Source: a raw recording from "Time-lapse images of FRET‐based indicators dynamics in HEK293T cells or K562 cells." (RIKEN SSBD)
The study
Clustered protocadherins are cell-surface adhesion proteins involved in neuronal self-recognition. The dataset tests FRET indicators of their binding between cells, comparing original with optimized linkers and matched with mismatched pairs.

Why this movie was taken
It is one of several optimized-linker, matched-pair recordings. Two live HEK293T populations were mixed and imaged 24 h later: one expresses mouse protocadherin γB2 with the donor mTurquoise2 in EC1, the other γB2 with the acceptor Venus in EC5; both lack the intracellular domain. Both panels show the same 27.6 x 7.2 µm field with a donor-acceptor cell contact: top, cyan, donor (405 nm excitation); bottom, yellow, acceptor excited directly at 515 nm, not a FRET channel. Single confocal plane, 60 frames, about 1.05 s apart, 0 to 61.7 s; 0.046 µm per pixel (raw 0.138). Between frames 10 (9.4 s) and 11 (10.6 s) a full-power 515 nm pulse was aimed at an undrawn 2.8 µm circle, about 84% from the left and 73% from the top of each panel, to bleach Venus. Donor brightening there would indicate FRET. Lightly smoothed; fixed contrast per channel; no drift or fading correction; one later frame omitted.

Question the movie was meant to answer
Do donor and acceptor signals at the contact change after the bleach pulse, and if so where, when and in which direction?

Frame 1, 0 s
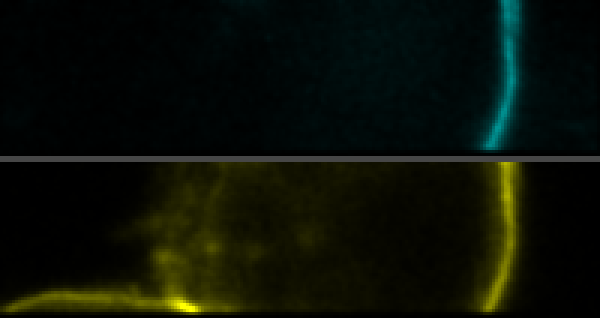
Two HEK293T cells meet at a junction built from matched protocadherin γB2. In other work, clustered protocadherins on opposing membranes bind head-to-tail through EC1-EC4, while cis contacts near the membrane help link these pairs into zipper-like arrays. This antiparallel binding should bring mTurquoise2 in EC1 of one cell's γB2 close to Venus in EC5 of its partner. Excited donor could then pass energy to Venus and be partly quenched. Without their intracellular domains, the proteins report mainly extracellular adhesion.

Before bleaching, both proteins are concentrated along the same slightly curved contact, as expected if trans binding traps them there. The acceptor cell probably lies to the left, where weak Venus haze and puncta suggest intracellular or out-of-focus protein; the donor cell would then lie to the right. Another Venus-rich membrane at the lower left has no visible donor, so it is either free surface or an acceptor-acceptor contact.

Overlap at this resolution shows shared location, not nanometre proximity. The pulse will destroy Venus on the lower part of the junction: if FRET is occurring, local mTurquoise2 should brighten as Venus dims. Later Venus recovery would indicate how readily acceptor protein is replaced there.

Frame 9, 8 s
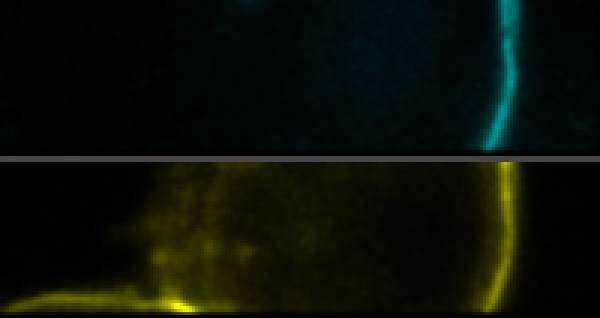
The junction holds steady through this pre-bleach interval: mTurquoise2-tagged and Venus-tagged γB2 stay concentrated along the same curved contact, which neither shifts nor comes apart. This fits a settled adhesion in which trans binding keeps γB2 at the interface, although individual molecules could still be exchanging unseen, because a uniformly labelled membrane hides turnover.

Venus dims slightly and gradually, both at the contact and on the membrane away from it. A loss shared by both places suggests fading from repeated 515 nm excitation rather than junctional γB2 being removed. mTurquoise2 shows no clear matching rise, but so small a Venus loss would be expected to unquench little donor, so this says nothing against FRET.

Inside the acceptor cell, faint Venus puncta shift and change in brightness, probably vesicles carrying γB2 or moving through the focal plane. The stable donor signal gives the baseline for judging any local jump after the pulse.

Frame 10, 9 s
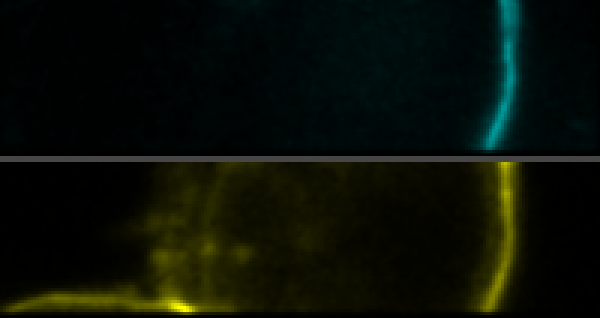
The junction is unchanged in this last frame before the pulse. mTurquoise2 and Venus γB2 still follow the same curved line with no break or local step in brightness, so this is the reference for judging the donor's response.

The acceptor cell's interior is a little easier to read. The brightest Venus puncta stay almost in place over this second, so this interval shows no directed transport. One of them, just on the junction side of a faint curved rim, is gaining contrast and now stands out about twice as strongly as two to three seconds earlier; it may be moving into focus. The puncta are probably γB2 in secretory or endocytic compartments. The rim runs through the row of puncta rather than bounding it, and Venus haze falls off only gradually over several micrometres toward a Venus-poor region near the junction. That region may be the nucleus, with the rim being γB2 in the nuclear envelope and adjoining ER, but the two puncta on its junction side would then have to lie above or below the nucleus, so this identification is weak. The layout still supports placing the acceptor cell to the left of the contact.

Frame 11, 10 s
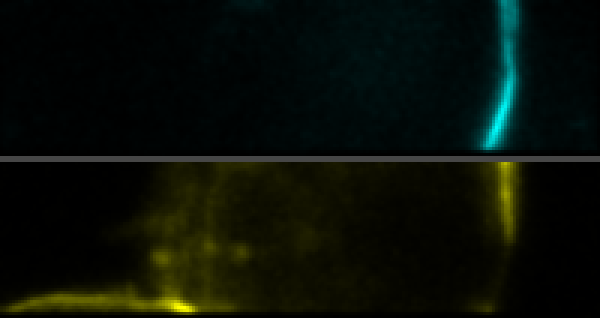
Along the lower junction, mTurquoise2 has lost its energy acceptor and now releases more of its energy as light. The pulse has nearly erased Venus there, leaving a trace at the contact's lower end, and the donor has brightened strongly along the same stretch within about a second. Above it, both signals stay near their earlier levels. This is the expected sign of FRET: before the pulse, donor in EC1 was probably within a few nanometres of Venus in EC5 across the two cells, as antiparallel γB2 binding predicts.

The junction keeps its shape and position, so the donor's rise is unlikely to come from membrane movement, and γB2 recruitment would hardly match the bleached stretch so quickly. Bleaching disables Venus without necessarily breaking adhesion. In other work, bleached YFPs sometimes formed a cyan-emitting product; this movie alone cannot exclude a contribution.

The fairly abrupt Venus boundary suggests that little intact acceptor has yet spread in from the neighbouring junction.

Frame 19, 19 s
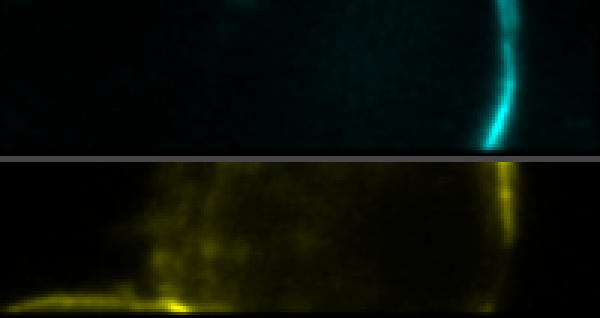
Bleached γB2 on the contact itself is staying put: almost no intact Venus has entered the lower junction in about nine seconds, and mTurquoise2 there remains about 60% brighter than before the pulse, still relieved of its acceptor. The Venus boundary is as abrupt as just after the pulse, and the trace at the contact's lower end does not spread. Freely diffusing membrane protein would probably have blurred that edge by now, so most junctional γB2 seems held in place, as expected if trans and cis binding form an extended lattice. Slow exchange hidden by noise remains possible.

A second pool of acceptor protein behaves differently. A faint Venus band about 1 µm inside the acceptor cell, running alongside the junction, was also bleached and is already filling in, from about a quarter to a third of its earlier brightness. It rises along its whole length rather than from the junction's edge, so this is probably mobile γB2 in cortical ER or in membrane just outside the focal plane.

The lasting donor rise argues against a brief effect of the pulse, but a stable cyan-emitting Venus product would persist too. Above the boundary, Venus fades only slightly, consistent with continued imaging.

Deeper in the acceptor cell, one punctum just on the junction side of the rim loses about half its contrast toward the end, perhaps by leaving focus, while its neighbours hold; none visibly travels to the junction.

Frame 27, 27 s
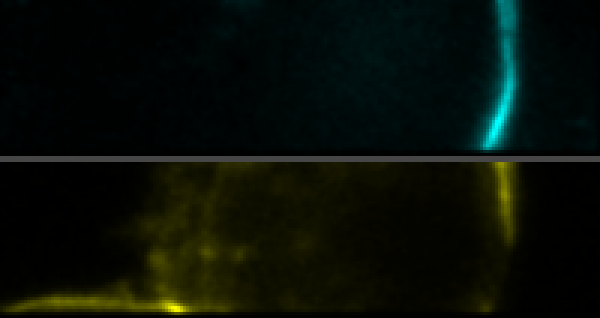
Venus-γB2 on the lower junction is still not being replaced about 17 seconds after the pulse, so mTurquoise2 there stays relieved of its acceptor. The donor-bright stretch and the Venus edge hold their positions, and any change in donor brightness is within flicker. A freely mobile membrane protein, at a typical 0.1 µm²/s, would by now have spread nearly 2 µm and softened that edge. This strengthens the case that most acceptor-cell γB2 on the contact is trapped in the adhesion. The donor pattern says less about donor-cell mobility, because a donor's brightness depends on whether intact Venus is nearby, wherever that donor came from.

The faint Venus band about 1 µm inside the acceptor cell has kept rising, more slowly now, to nearly two fifths of its earlier brightness. Some acceptor protein is therefore mobile over these seconds, which makes the stillness of the junction line more telling.

Venus on the unbleached junction dims further and a little faster than on the cell's other membrane. Imaging fade probably accounts for most of this, though slight exchange with the dark stretch could add to it.

The punctum just on the junction side of the rim is distinct again in nearly the same place, so it probably only drifted out of focus.

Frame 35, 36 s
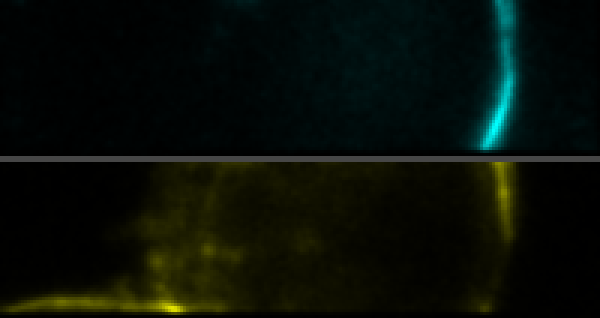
The junction keeps the state set by the pulse: about 26 seconds on, the lower stretch still lacks intact Venus, and mTurquoise2 there remains bright, with no downward trend beyond flicker. By now, protein diffusing at 0.1 µm²/s would typically have spread more than 2 µm, most of the way along the bleached stretch. The Venus edge has blurred by perhaps less than half a micrometre, which would put most acceptor γB2 nearer 0.005 µm²/s or below, a rough limit. Because these proteins lack their intracellular domains, a cytoskeletal anchor acting through that region cannot explain this; trans and cis binding of the ectodomains probably does. In other work, the related γB4 without its intracellular domain formed an ordered zigzag array between HEK293 cells (PMC11830823).

Venus above the edge dims slightly further, as does Venus elsewhere in the acceptor cell, consistent with imaging fade. No clear donor rise accompanies it. The mobile band beside the junction has nearly levelled off at about two fifths of its earlier brightness, so only part of that pool exchanges on this timescale.

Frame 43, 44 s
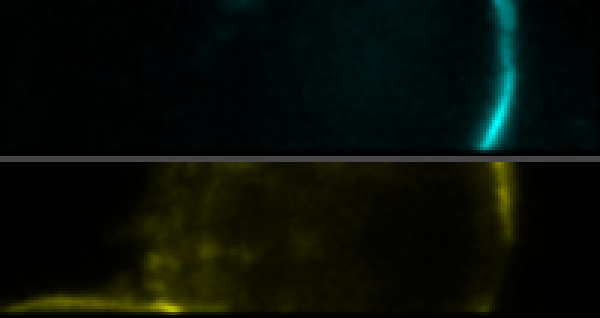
The junction remains in its post-pulse state about 34 seconds on: intact Venus-γB2 has not visibly refilled the lower stretch, and mTurquoise2 there stays bright, with at most a 2 to 4% decline that flicker could explain. The Venus edge is still recognisable in nearly the same place, though somewhat softer than just after the pulse. The trace at the contact's lower end holds steady and does not spread upward, so replacement along the line is not evident from either side.

This persistence limits exchange over micrometres but does not measure how long each trans bond lasts. A γB2 molecule could unbind and rebind a neighbour within the bleached stretch without changing either signal, because its new partner would also carry dark Venus. Fresh γB2 delivered from inside the cell could also arrive too slowly to register, as membrane turnover usually takes minutes.

Venus dims a little further on the unbleached junction and elsewhere in the acceptor cell, fitting continued imaging fade. The donor there does not clearly rise; slight donor fading could mask a small unquenching.

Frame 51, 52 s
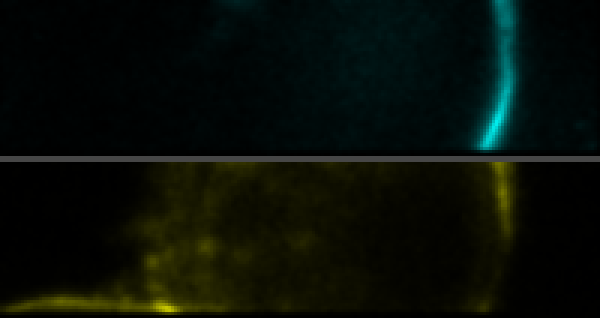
The lower junction still lacks intact Venus-γB2 about 42 seconds after the pulse, so its mTurquoise2 remains brighter than the donor above. The relieved donor is now dimming beyond flicker, to about 7% below its early post-pulse level. The loss is uneven: about 10% just below the Venus boundary and only about 2% near the contact's lower end, while the donor above the boundary has also lost about 4%. Donor photobleaching can explain part of this, and a donor relieved of FRET usually bleaches faster than a paired one (PMC6338835), but bleaching alone should not spare the lower end. The contact line has also widened slightly, so the membranes may be tilting or leaving focus. A little intact Venus entering near the boundary could re-quench donor there; the line below it does not strengthen, although imaging fade could hide a gain of a few percent. The movie does not separate these causes.

Venus continues to fade on the unbleached junction and on the acceptor cell's other membrane, which could conceal such a small refill. Within that cell the main puncta stay near their places, but the one just on the junction side of the rim has dimmed again, so delivery of γB2 to the contact is still not evident.

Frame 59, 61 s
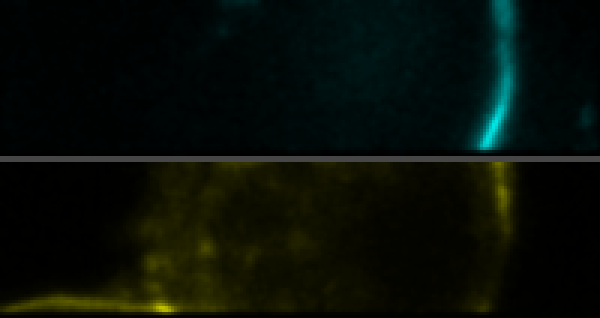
The γB2 junction keeps the pattern the pulse made. About 51 seconds on, intact Venus has not visibly refilled the lower stretch, and mTurquoise2 there remains brighter than the donor above. The donor dimming has progressed, to about 10% below the early post-pulse level, again more near the Venus boundary than at the contact's lower end; the unbleached donor has lost nearly as much. This looks more like general fading or a slight tilt of the contact than loss of the FRET change, though weak re-quenching near the boundary remains possible. Acceptor γB2 on the line therefore exchanges little over micrometres within a minute, as expected for a trans- and cis-linked lattice.

In the last frame, a small mTurquoise2 spot brightens to the right of the contact, without a Venus counterpart, just beside a much fainter spot that has been there throughout. It is probably a γB2-carrying vesicle entering focus, which supports placing the donor cell on that side; one frame cannot show its direction or destination.

Overall, local Venus loss and a prompt, lasting donor rise point to FRET between matched γB2 across the contact. Mismatched-pair and Venus-only bleaching controls would test binding specificity and any cyan-emitting photoproduct.

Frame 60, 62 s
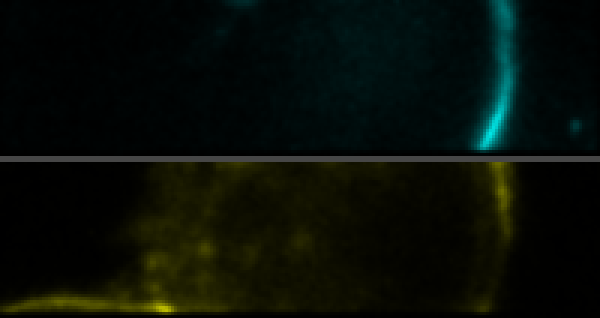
A compartment in the donor cell lights up in the 405 nm channel: the mTurquoise2 spot right of the contact now lies about 0.6 µm away, nearer the junction and slightly lower, and is brighter and more compact. If it is the same object, its speed of roughly 0.6 µm/s fits microtubule motor transport, since most vesicles diffuse less than that in a second. The new position, however, falls almost exactly where a much fainter spot has stayed since the start. The moving vesicle may have passed over that resident structure, or two separate objects may have come into focus one after the other, so transport is only one reading. Light at 405 nm can also excite autofluorescent organelles, so γB2 content is unproven. The spot remains about 3.6 µm from the contact, so this is not delivery.

The junction itself does not change. The lower stretch still lacks intact Venus and its mTurquoise2 stays brighter than the donor above, about 51 seconds after the pulse. This is the final frame, so the verdict stands: a prompt, local, lasting donor rise consistent with FRET, and little acceptor exchange along the contact.

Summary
Two HEK293T cells adhere through matched protocadherin γB2. In other work, opposing γB2 molecules bind head-to-tail (PMC5106212), which should place mTurquoise2 in EC1 near Venus in EC5 so that Venus partly quenches the donor. From 0 to 9 s both tags lined the same contact, as expected if trans binding retains γB2 there.

At 10 s, the first frame after the pulse, Venus on the lower stretch had fallen by about 85 to 90% and mTurquoise2 there had risen by about 60%. The upper junction, which kept its Venus, changed little. The donor stayed clearly raised to 62 s, although after about 40 s it slipped to roughly 10% below its post-pulse level. The Venus edge softened only from about 0.5 to 0.7 µm, so acceptor γB2 on the contact exchanged little over micrometres. This suits a trans- and cis-linked lattice that needs no intracellular domain. Venus also faded elsewhere, by about a quarter on the donor-free membrane, probably from imaging; the unbleached contact faded somewhat more.

The contact was not quite fixed: it shifted about 0.2 to 0.3 µm toward the acceptor cell over the minute and its line widened slightly. This is too slow and too slight to explain the donor's jump.

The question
Yes, both signals change after the pulse. Between 9 and 10 s, Venus falls sharply along the lower junction while mTurquoise2 rises along the same stretch. Neither changes comparably above it. The donor there is still well above its pre-pulse level at 62 s, and Venus on the contact line does not visibly return.

The movie answers the question clearly for location, timing and direction, and it supports FRET between matched γB2. It answers only partly for mechanism. Sister recordings help: a similar Venus loss raised the donor by about 30 to 40% in three other optimized-linker contacts but only about 15 to 18% in two with the original linkers. A linker-dependent rise is hard to explain by a cyan-emitting Venus product alone, although donor-to-acceptor ratios may differ between contacts. Venus-only, donor-only and mismatched controls would still be needed.

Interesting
1. A faint Venus band about 1 µm inside the acceptor cell, alongside the bleached contact, recovers from about a quarter to two fifths of its earlier brightness, with a time constant near 9 s, while the contact line stays dark. The recovery is well above noise and even along the band. A mobile pool in cortical ER or out-of-focus membrane is a guess. It would make a useful internal reference for the trapped protein. Z-stacks, an ER marker and a trans-binding mutant would test it.

2. After about 40 s the donor dims most just below the Venus boundary and hardly at the contact's lower end. Photobleaching, tilt of the contact and slow re-quenching could all contribute. The gradient is measurable, its cause is not settled. Longer recording with donor-only and Venus-only fading controls would separate them.

3. The bright corner of the donor-free Venus membrane slides steadily about 1 µm away from the contact by 62 s, starting before the pulse. The acceptor cell may be remodelling its edge, but the corner lies where the membrane leaves the field, so a small sideways shift could look the same. A wider field and a membrane dye would test it.

4. The 405 nm haze over the acceptor side rises by about a quarter from start to end, beginning before the pulse, and a small patch there nearly doubles, while the donor side does not change. Autofluorescence, overlapping donor membrane or donor γB2 internalised by its neighbour are possible; transfer is a guess. Untransfected cells, z-stacks and endosome markers would distinguish them.

